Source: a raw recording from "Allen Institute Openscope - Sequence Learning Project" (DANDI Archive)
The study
Head-fixed mice on a running wheel passively watch three 2 s greyscale natural movie clips (A, B, C) while a multi-plane two-photon microscope images four visual cortical areas at two depths each. Random-order sessions come before and after training sessions, in which A-B-C repeats for 50 min, followed by 20 min of random order. The study asks whether cortical neurons come to predict a learned sequence, and whether this is common to several areas.

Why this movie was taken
It is one recording of many, not chosen for what it shows. It is from a training session (repeats 275-285 of 500, 28 min in; one earlier training session). Awake male mouse 684475, 105 days old, Cux2-CreERT2;Camk2a-tTA;Ai93: GCaMP6f in upper-layer excitatory neurons brightens when a cell fires. Posteromedial visual cortex (PM), 176 µm deep. Left: fluorescence, fixed contrast. Right: dF/F against each pixel's median in this clip, 0% black to +61% white, so lasting brightness is removed. The clip lasts 59.26 s in 142 frames, about 0.42 s apart, each averaging 4 raw frames, so fast changes are blurred. Pixels are 1.21 µm. Clip onsets come every 2 s (A at 0.8 s, B at 2.8 s, C at 4.8 s, and so on). Recorded running speed is 0 throughout. Flickering speckle is noise; the authors' cell segmentation failed here; they corrected motion.

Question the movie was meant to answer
Which cells, if any, change in brightness, when, and does this relate to the clips or their order?

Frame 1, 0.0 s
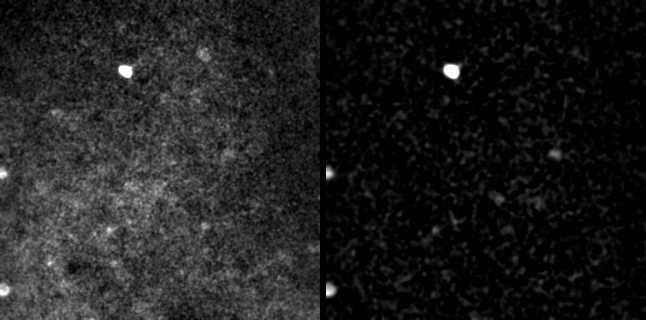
Layer 2/3 excitatory neurons of the posteromedial visual area receive input from primary visual cortex and other visual areas, along with feedback and modulatory signals tied to arousal. When one fires, calcium enters through voltage-gated channels and GCaMP6f brightens within a fraction of a second. It then fades over roughly a second or less after a short burst, longer after sustained firing. Upper-layer neurons usually fire sparsely, so most should be dark at any instant. The experiment asks whether, after hundreds of A-B-C repeats, cells respond to one clip, or anticipate the next, rather than firing on their own schedule.

The mouse is stationary and clip C is about 1.2 s old. The network is in this sparse state: one soma in the upper part of the field is far above its own median, saturating the dF/F scale, and so has probably just fired a burst or is still firing. Two cells cut by the left edge are also active, and a weaker soma-sized rise right of centre may be a fourth. The surrounding tissue shows mostly diffuse fluorescence, probably from neuropil and out-of-focus cells, with few resolvable somata. One frame cannot show when these transients began or whether clip C drove them.

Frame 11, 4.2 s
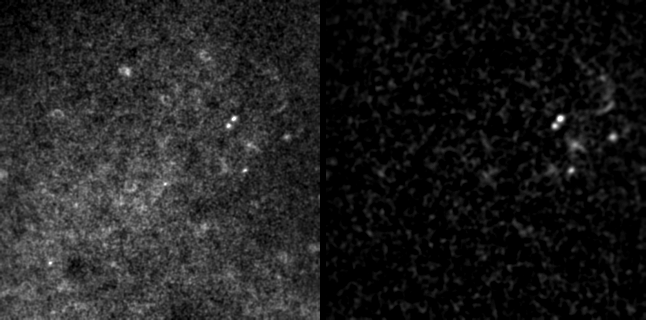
Firing in PM passes briefly from cell to cell rather than recruiting the population together. The first bright soma decays over about 2 s, with a small extra rise at 1.7 s, and is back near its median by 2.9 s, so at 0.0 s it was probably at or just past the end of a burst; the two left-edge cells fade faster. A soma to its right already brightens at 0.4 s, late in C, and saturates at 0.8 s as A begins; a neighbour just below the first soma peaks at 1.3 s. The 0.42 s averaging cannot say whether late C, A itself or spontaneous firing drives them. Single cells lower in the field follow at 1.7, 2.1 and 2.9 s, then almost none is active at 3.4 s, early in clip B.

At 4.2 s, 1.4 s into B, several spots smaller than somata and a curved strand light up together in one patch of tissue. The landmarks elsewhere stay in place and equally sharp, so this is more probably calcium in pieces of dendrite or axon than a shift of focus. One cycle cannot establish clip preference.

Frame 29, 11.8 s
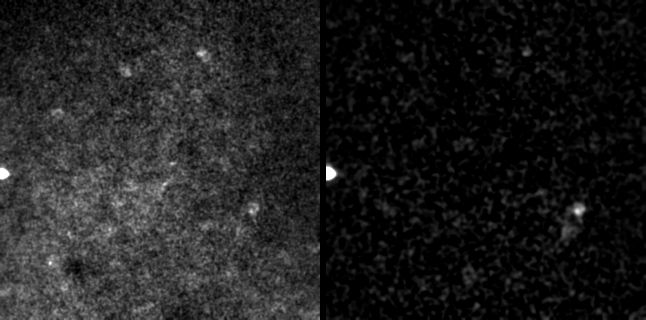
The same fine processes light up again at the same point of clip B, the first sign of clip-linked activity. At 10.1 s, 1.3 s into B, the cluster of spots and the curved strand that appeared 1.4 s into B at 4.2 s return together and strongly; by 10.5 s only a faint soma and specks remain. They had been nearly dark since 4.6 s. Landmarks elsewhere keep their sharpness, so a calcium signal in the dendrite or axon of one or a few neurons is likelier than movement.

Other PM neurons fire in turn. A lower-right soma brightens 1.1 s into C at 5.9 s and again 1.0 s into C at 11.8 s. The upper soma that saturated as A began at 0.8 s now rises at 6.3 s, about 0.5 s before A, and saturates at 6.7 s, so A cannot have started it; late-C drive or anticipation of A remain. Far below it a smaller element with a tail, probably a dendrite, lights up. Two cells follow at 8.0 s, midway through A; the one beside the dark vessel-like gap also fired there at 2.1 s. By 9.2 s, early in B, almost no cell is active.

A left-edge cell saturates by 11.8 s, mid-C, as it was active mid-C at 0.0 s, but it barely rises in the C between, so any C preference is unreliable.

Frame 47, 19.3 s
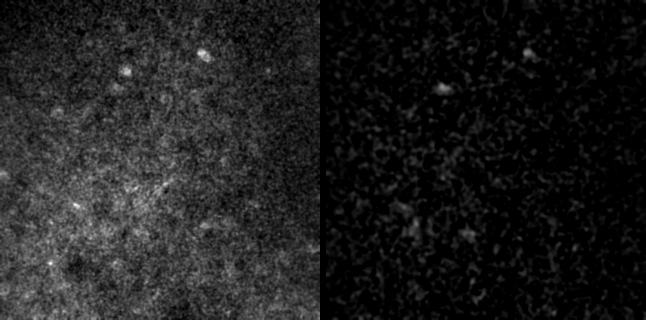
Several PM elements now fire at fixed points of the A-B-C loop. The fine processes light up for a third time at 16.4 s, 1.6 s into B, spots and strand together as at 4.2 and 10.1 s. The upper soma again starts at the very end of C, at 12.6 and 18.5 s, and a neighbour to its left and below follows one frame later, at 13.0 and 18.9 s, early in A. The same order appeared at 0.8 and 1.3 s. Since the upper soma leads the clip change, late-C drive or anticipation of A is likelier for it than a response to A, whereas the neighbour may respond to A itself.

A lower-right soma fires 0.9 s into C at 17.7 s, its third C in a row. The left-edge cell fades by 13.4 s and saturates again by 18.5 s, late in C, though it skipped an earlier C.

Between these events the network is nearly silent, late in A and early in B. At C onset (16.8 s) a cell cut by the right edge saturates, while a diffuse band, probably neuropil or out-of-focus dendrites, briefly rises elsewhere. Three cycles are few, so chance is not yet excluded.

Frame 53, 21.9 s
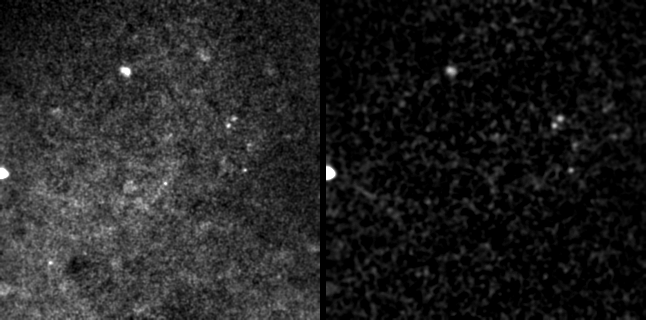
One upper-layer neuron fires a strong burst 1.0 s into A: at 19.8 s its soma saturates and several dendrites light up, the longest a straight process. This is probably calcium entry driven by action potentials travelling back into the dendrites. The dendrites are nearly dark by 20.2 s, whereas the soma stays saturated until 21.4 s and drops by 21.9 s. Thin dendrites probably clear calcium faster than the soma, so this fits one brief burst followed by slow decay, although clipping of the somatic signal could hide later spikes. Its glow into B therefore need not be a response to B. The cell just below it, active at 18.9–19.3 s, is a separate, weaker one.

Two lower somata rise briefly at 19.8 and 20.2 s; the first has fired 0.6–1.0 s into every A so far. The network is then quiet until the left-edge cell that fired in C at 11.8 and 18.1 s saturates 1.1 s into B, which weakens its preference for C. The fine processes active in the three previous B clips begin to brighten again at the same moment, more weakly, which supports a recurring calcium signal in dendrite or axon.

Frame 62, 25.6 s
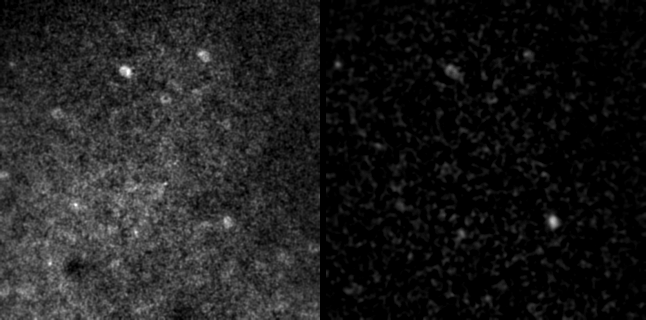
Clip-linked firing becomes convincing in a few PM neurons, while the rest of the population stays sparse. The upper soma saturates at 24.8 s, as A begins, after a faint rise at 24.0 s; the cell just below the long-bursting neuron follows at 25.2 s, and a lower soma at 25.6 s, 0.8 s into A. The first two have now fired in that order around five A onsets in succession, and the lower soma has fired 0.6–1.0 s into each A. A short chain of cells therefore follows the C–A change. The upper soma often leads A, so late-C drive or anticipation suits it; the other two may respond to A.

The left-edge cell stays active from late B, dips at 23.1 s and saturates again by 24.0 s, 1.2 s into C, so it is not selective for C alone. A second left-edge cell, lower down, also fires at 24.0 s.

At 22.3 s, late in B, the fine processes are still faintly lit and a soma right of centre fires beside them; at 22.7 s the right-edge cell joins it, as both did at 16.4–16.8 s. In a fixed order, these repeats cannot distinguish clip responses from learned prediction.

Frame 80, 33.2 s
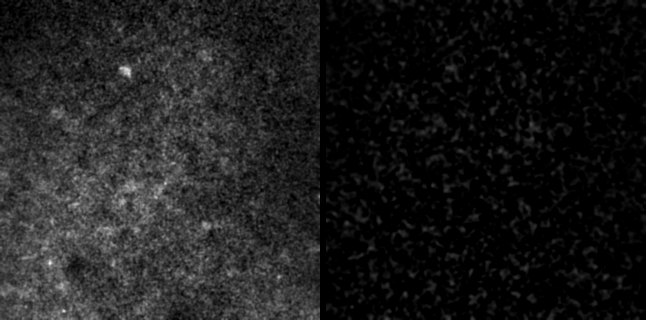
A B-linked signal in fine neuronal processes now looks established. At 28.2 s, 1.4 s into B, several spots smaller than somata and a curved strand light up together in one patch of tissue, then almost vanish by 28.6 s. The same elements have lit up 1.1–1.6 s into each of the five B clips so far. The constant landmarks elsewhere neither sharpen nor move, so focus change is an unlikely cause. These are probably dendrite segments or axonal swellings of one or a few neurons, with the soma outside the plane.

The lower soma that rose in A is silent by 26.9 s. At 29.8 s, 1.0 s into C, the left-edge cell saturates and the lower-right soma fires with it, as it has about 1 s into every complete C except the last. Around A onset at 30.8 s the upper soma and its follower stay silent, their first miss, yet the lower soma still fires on time at 31.5 s together with two other lower cells. One of these, bright to 31.9 s, is not the gap-side cell of 8.0 s, which lies about 36 µm away and rises only weakly. By 33.2 s, early in B, the population is quiet again.

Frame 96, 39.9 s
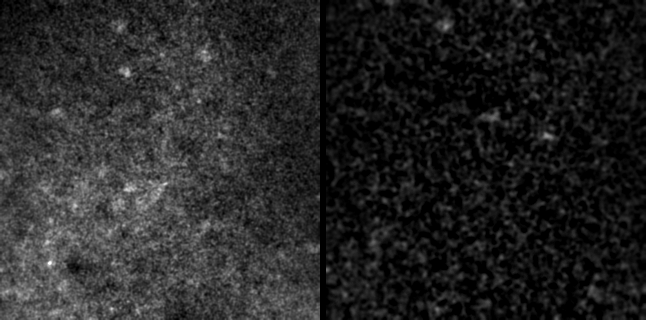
The B-linked processes and the C–A chain both recur, and A itself is not what starts the chain. At 34.0 s, 1.2 s into B, the spots and curved strand light up together as strongly as in any earlier cycle, and are fading by 34.5 s. The lower-right soma fires at 35.7–36.1 s, again about 1 s into C.

At 36.1 s, some 0.7 s before A, the left-edge cell and the upper soma saturate together; neither is raised at 35.7 s. The upper soma, with a short process that is probably a dendrite, peaks at 36.6 s and has faded by 37.4 s. Such a lead rules out A as the trigger and leaves late-C drive or anticipation of A. The cell below the long-bursting neuron follows at 37.0 s, just after A begins, and a lower-right soma at 37.8 s, 1.0 s into A, each at its usual place.

At 39.9 s, 1.1 s into B, an upper soma rises weakly and a spot near the usual patch brightens, but it differs in position and the recurring processes are still dark.

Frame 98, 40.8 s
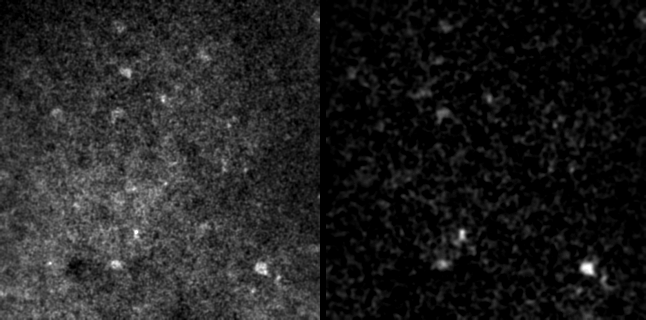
The processes linked to B light up again: at 40.3 s, 1.5 s into B, several spots smaller than somata and curved strands brighten together in the right half of the tissue, then nearly vanish by 40.8 s, around C onset. The same elements have now responded in seven consecutive B clips, 1.1–1.6 s after onset. Probably stretches of dendrite or axon of one or a few neurons carry a brief calcium signal, and thin processes clear calcium quickly. The cell bodies elsewhere do not shift, and the tissue as a whole is only slightly brighter, so focus change is not needed to explain it.

A lower-right soma rises with them but grows to near saturation by 40.8 s, so its activity follows a separate course. It was silent in the earlier cycles and probably owns none of the processes. As B gives way to C, a soma near the vessel-like gap, a small bright element above it and an upper soma also rise. Frame averaging cannot say whether late B or C drives them.

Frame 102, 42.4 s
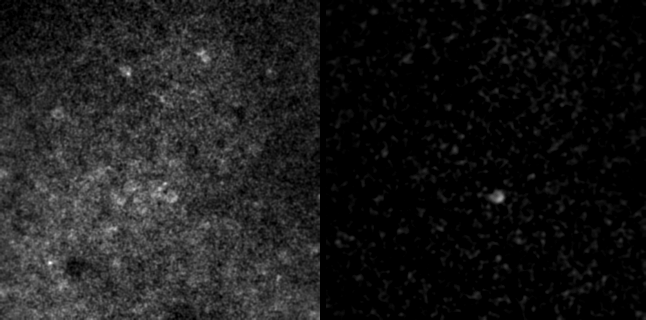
The cells that rose as B gave way to C fall quiet quickly, and firing passes to different neurons later in C. By 41.2 s, 0.4 s into C, the upper soma and small bright element are back near their medians and the soma by the vessel-like gap is almost dark. The lower-right soma drops steeply, then fades out by 42.0 s, as expected when calcium clears after a short burst. None was sustained by C, so these rises more probably belong to late B or spontaneous firing. The tissue does not shift as they fall, so this is probably a real end of firing.

A different upper soma brightens weakly at 41.6–42.0 s and is gone at 42.4 s, when a single ring-shaped soma in the middle of the field rises, 1.6 s into C. The same cell fired 1.5 s into C at 6.3 s and weakly 1.6 s into C at 24.4 s, so it may prefer late C, but it skips cycles. The left-edge cell and the lower-right soma that usually fires 1 s into C both stay silent this time: their C-linked firing is unreliable, even when other elements keep their place in the loop.

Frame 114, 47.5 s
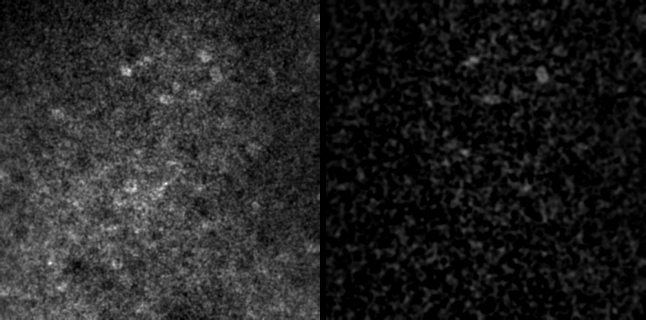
The processes that lit up in every earlier B clip fail for the first time, and a different neuron's branches appear instead. At 45.8 s, 1.0 s into B, several branches meeting at a thick junction brighten together and are dark by 46.7 s. Their shape suggests dendrites rather than axon, probably invaded by back-propagating spikes. They lie about 110 µm from the usual patch and had not lit up before, so they are one neuron's own event and add nothing to the B link. A compact element with a tail far to the lower right, also active at 6.7 s, rises at 45.4 s, before them, and is probably separate.

The C–A chain keeps its order: the upper soma is strong at 42.9 s, as A begins, its follower is weak at 43.3 s, and the lower soma fires at 43.7 s. Another lower soma, 1.3 s into A at 44.1 s, is not the gap-side cell of 8.0 s.

Around C onset a soma right of centre (46.7 s) and the right-edge cell (strongest at 47.1 s) brighten, the same cells as at 22.7 s, so their link to the B–C change gains support. At 47.5 s several upper somata rise weakly, so weak firing or a slight focus change is possible.

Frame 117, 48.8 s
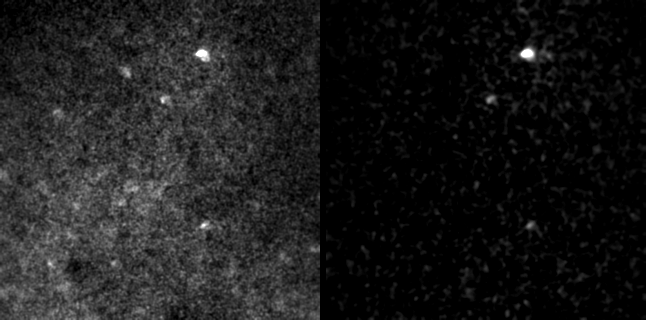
Firing again gathers around the change from C to A. At 48.8 s, as A begins, the upper soma that starts the C–A chain saturates, and a soma below and to its left, not its usual follower, rises weakly; neither is raised at 48.3 s. Its onset here resembles 24.8 and 42.9 s, whereas at 36.1 s it led A by 0.7 s, so its timing varies. Visual latency leaves little time for A to drive so large a signal, so late-C drive or anticipation remains plausible, but frame averaging hides the exact onset.

Other fine processes light up during C: at 47.9 s, 1.1 s into the clip, a short, thick segment near the right edge and a curved strand brighten, then vanish by 48.3 s. These are probably dendrites. They are not the elements that recur in B, so they do not weaken that link. The weak upper-soma rises also fade by then.

A lower-right soma fires strongly and alone 1.5 s into C, then falls steeply by 48.8 s, consistent with a short burst. The left-edge cell and the soma that usually fires 1 s into C stay silent, missing C again.

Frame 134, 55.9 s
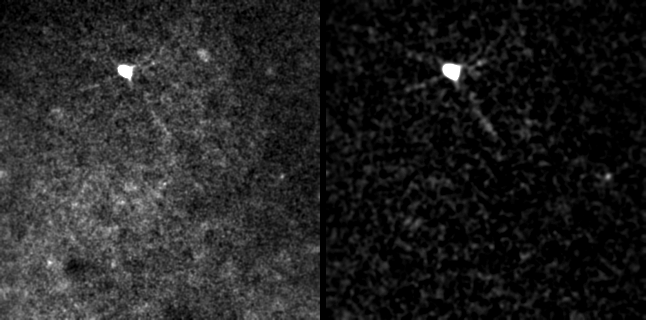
One upper-layer neuron fires repeatedly across the change from C to A. Its soma saturates at 53.4 s, 0.6 s into C, falls well back by 54.2 s, then saturates again at 54.6 s with its dendrites lit, and once more at 55.9 s, 1.1 s into A, when the dendrites are clearer. Thin dendrites lit in separate frames point to fresh spikes invading them rather than slow decay. This is the long-bursting cell of 19.8 s; it fires in C as well as A, so it is not selective for A.

The C–A chain also runs: the upper soma starts at 48.8 s with its follower at 49.2 s, then at 54.2 s, about 0.6 s before the next A, with its follower at 55.1 s. Its early start again favours late-C drive or anticipation over a response to A. Two left-edge cells saturate at 53.8–54.6 s in C; all have faded by 55.9 s.

The right-side processes reappear at 52.1 s, 1.3 s into B, after failing in the previous cycle, and the soma beside them (52.5 s) and the right-edge cell (53.0 s) follow as B gives way to C, so this order is also repeated.

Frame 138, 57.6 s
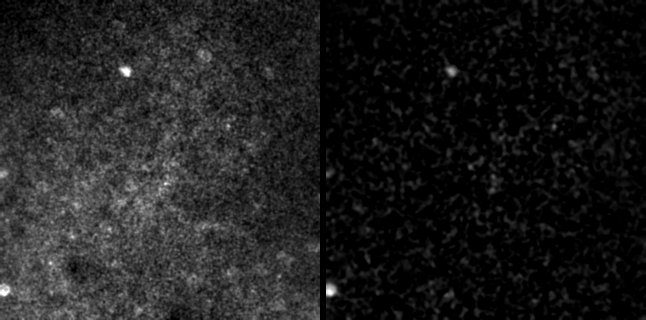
The long-firing upper neuron stops and clears its calcium as A gives way to B. Its dendrites, lit at 55.9 s, are dark by 56.3 s, still within A. Its soma stays saturated until 56.7 s, then falls steadily and is only weakly above its median by 57.6 s, 0.8 s into B. The same order followed the burst at 19.8 s. This supports fresh spikes late in the episode, about 1 s into A, and leaves its glow into B as residual calcium rather than a response to B. It remains bright in plain fluorescence, so its resting GCaMP signal is probably high.

The rest of the population is nearly silent around the A–B change, as in earlier cycles. At 57.6 s the lower of the two left-edge cells brightens strongly, having been dark at 57.2 s, while the one above it barely rises. The lower cell was active about 1 s into C at 0.0, 17.7, 24.0 and 53.8 s, so firing in B shows it is not selective for C. The B-linked processes show only faint specks, but they usually appear later in the clip.

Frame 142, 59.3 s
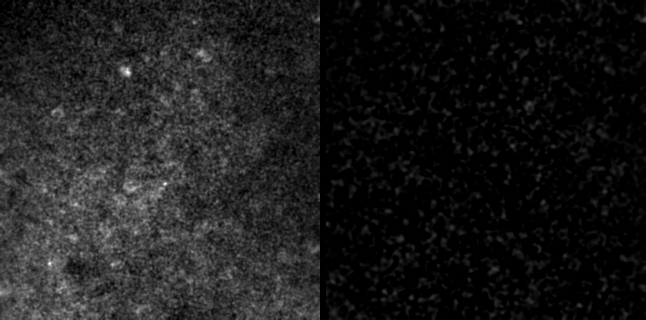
The B-linked processes light up again, making them one of the most repeatable signals in this recording. At 58.0 s, 1.2 s into B, several compact spots and a short strand brighten together; by 58.4 s the same spots persist faintly, and by 58.8 s, at C onset, they are nearly dark. Fading in place, with unchanged landmarks around them, fits calcium clearing from thin dendrites or axonal swellings. They have lit up more than 1 s into nine of ten B clips, at varying strength, which suggests a drive from some scene within B rather than from its onset. Fixed order alone cannot separate this from learned timing.

The lower-left-edge cell is still strongly raised at 58.0 s, then falls almost to its median by 58.4 s, so it probably fired briefly mid-B. The long-firing upper neuron is back near its median by 58.0 s. The right-edge cell rises weakly at C onset, its usual place. By 59.3 s, 0.5 s into C, PM is almost silent: the clip-linked elements are few, but several keep their place in the loop cycle after cycle, while other cells fire irregularly.

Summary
Upper-layer neurons in PM integrate visual input, feedback and arousal signals and fire sparsely. GCaMP6f reports their spikes as calcium rises that outlast firing. Here few cells are active at once, but several fire at fixed points of the 6 s loop. Late in C (for example 6.3, 18.5, 36.1, 54.2 s) or as A begins, an upper soma fires; a neighbour follows early in A (1.3, 18.9, 37.0, 55.1 s), each at nine of ten A onsets. A lower soma fires 0.6–1.0 s into nine of ten A clips. Late A to mid B is quiet. Then small spots and strands, probably dendrite or axon, light up 1.1–1.6 s into nine of ten B clips (4.2, 10.1, 16.4, 22.3, 28.2, 34.0, 40.3, 52.1, 58.0 s), failing once, around 45.8 s. A soma beside them and a right-edge cell often mark the B–C change, and a lower-right soma fires about 1 s into most C clips. A left-edge cell and the bursting neuron (19.8, 53.4–55.9 s) are less regular.

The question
The movie answers most of it. Loop phase explains over 40% of the variance at 17 of 111 active sites (some belonging to the same processes), and at none when other periods are tried. Fixed order alone cannot separate clip from order, but the same cells can be found in a random-order recording of this mouse three days later. There the processes light up in all five B clips, weakly in one, after grey, A or C; the upper soma fires late in all ten C clips, whatever follows; and the lower soma fires in all seven A clips. These are mainly responses to clip content. PM and AM neurons are known to fire at specific movie segments [PMC10619982]. Both recordings follow training, so learned changes, including late-C firing as a prediction of A, remain open. A session before training would be needed.

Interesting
1. The B processes brighten together without any shift or sharpening of landmarks, so movement is unlikely. They probably belong to one or a few neurons whose somata are outside the plane. I am confident of the B link, unsure of the source. Volumetric imaging would trace them.

2. The bursting neuron's dendrites light up at 19.8, 54.6 and 55.9 s, then darken while its soma glows. Spikes probably invade the dendrites, and thin processes clear calcium faster. It is not locked to the loop. I am fairly confident of the order, less of the cause. Faster imaging with a patch recording would test it.

3. The upper soma may start up to 0.7 s before A, so A does not trigger it. A late-C scene is the simplest drive; a prediction of A launched by C is possible, with low confidence. Comparing random-order sessions before and after training, with pupil tracking, would test it.

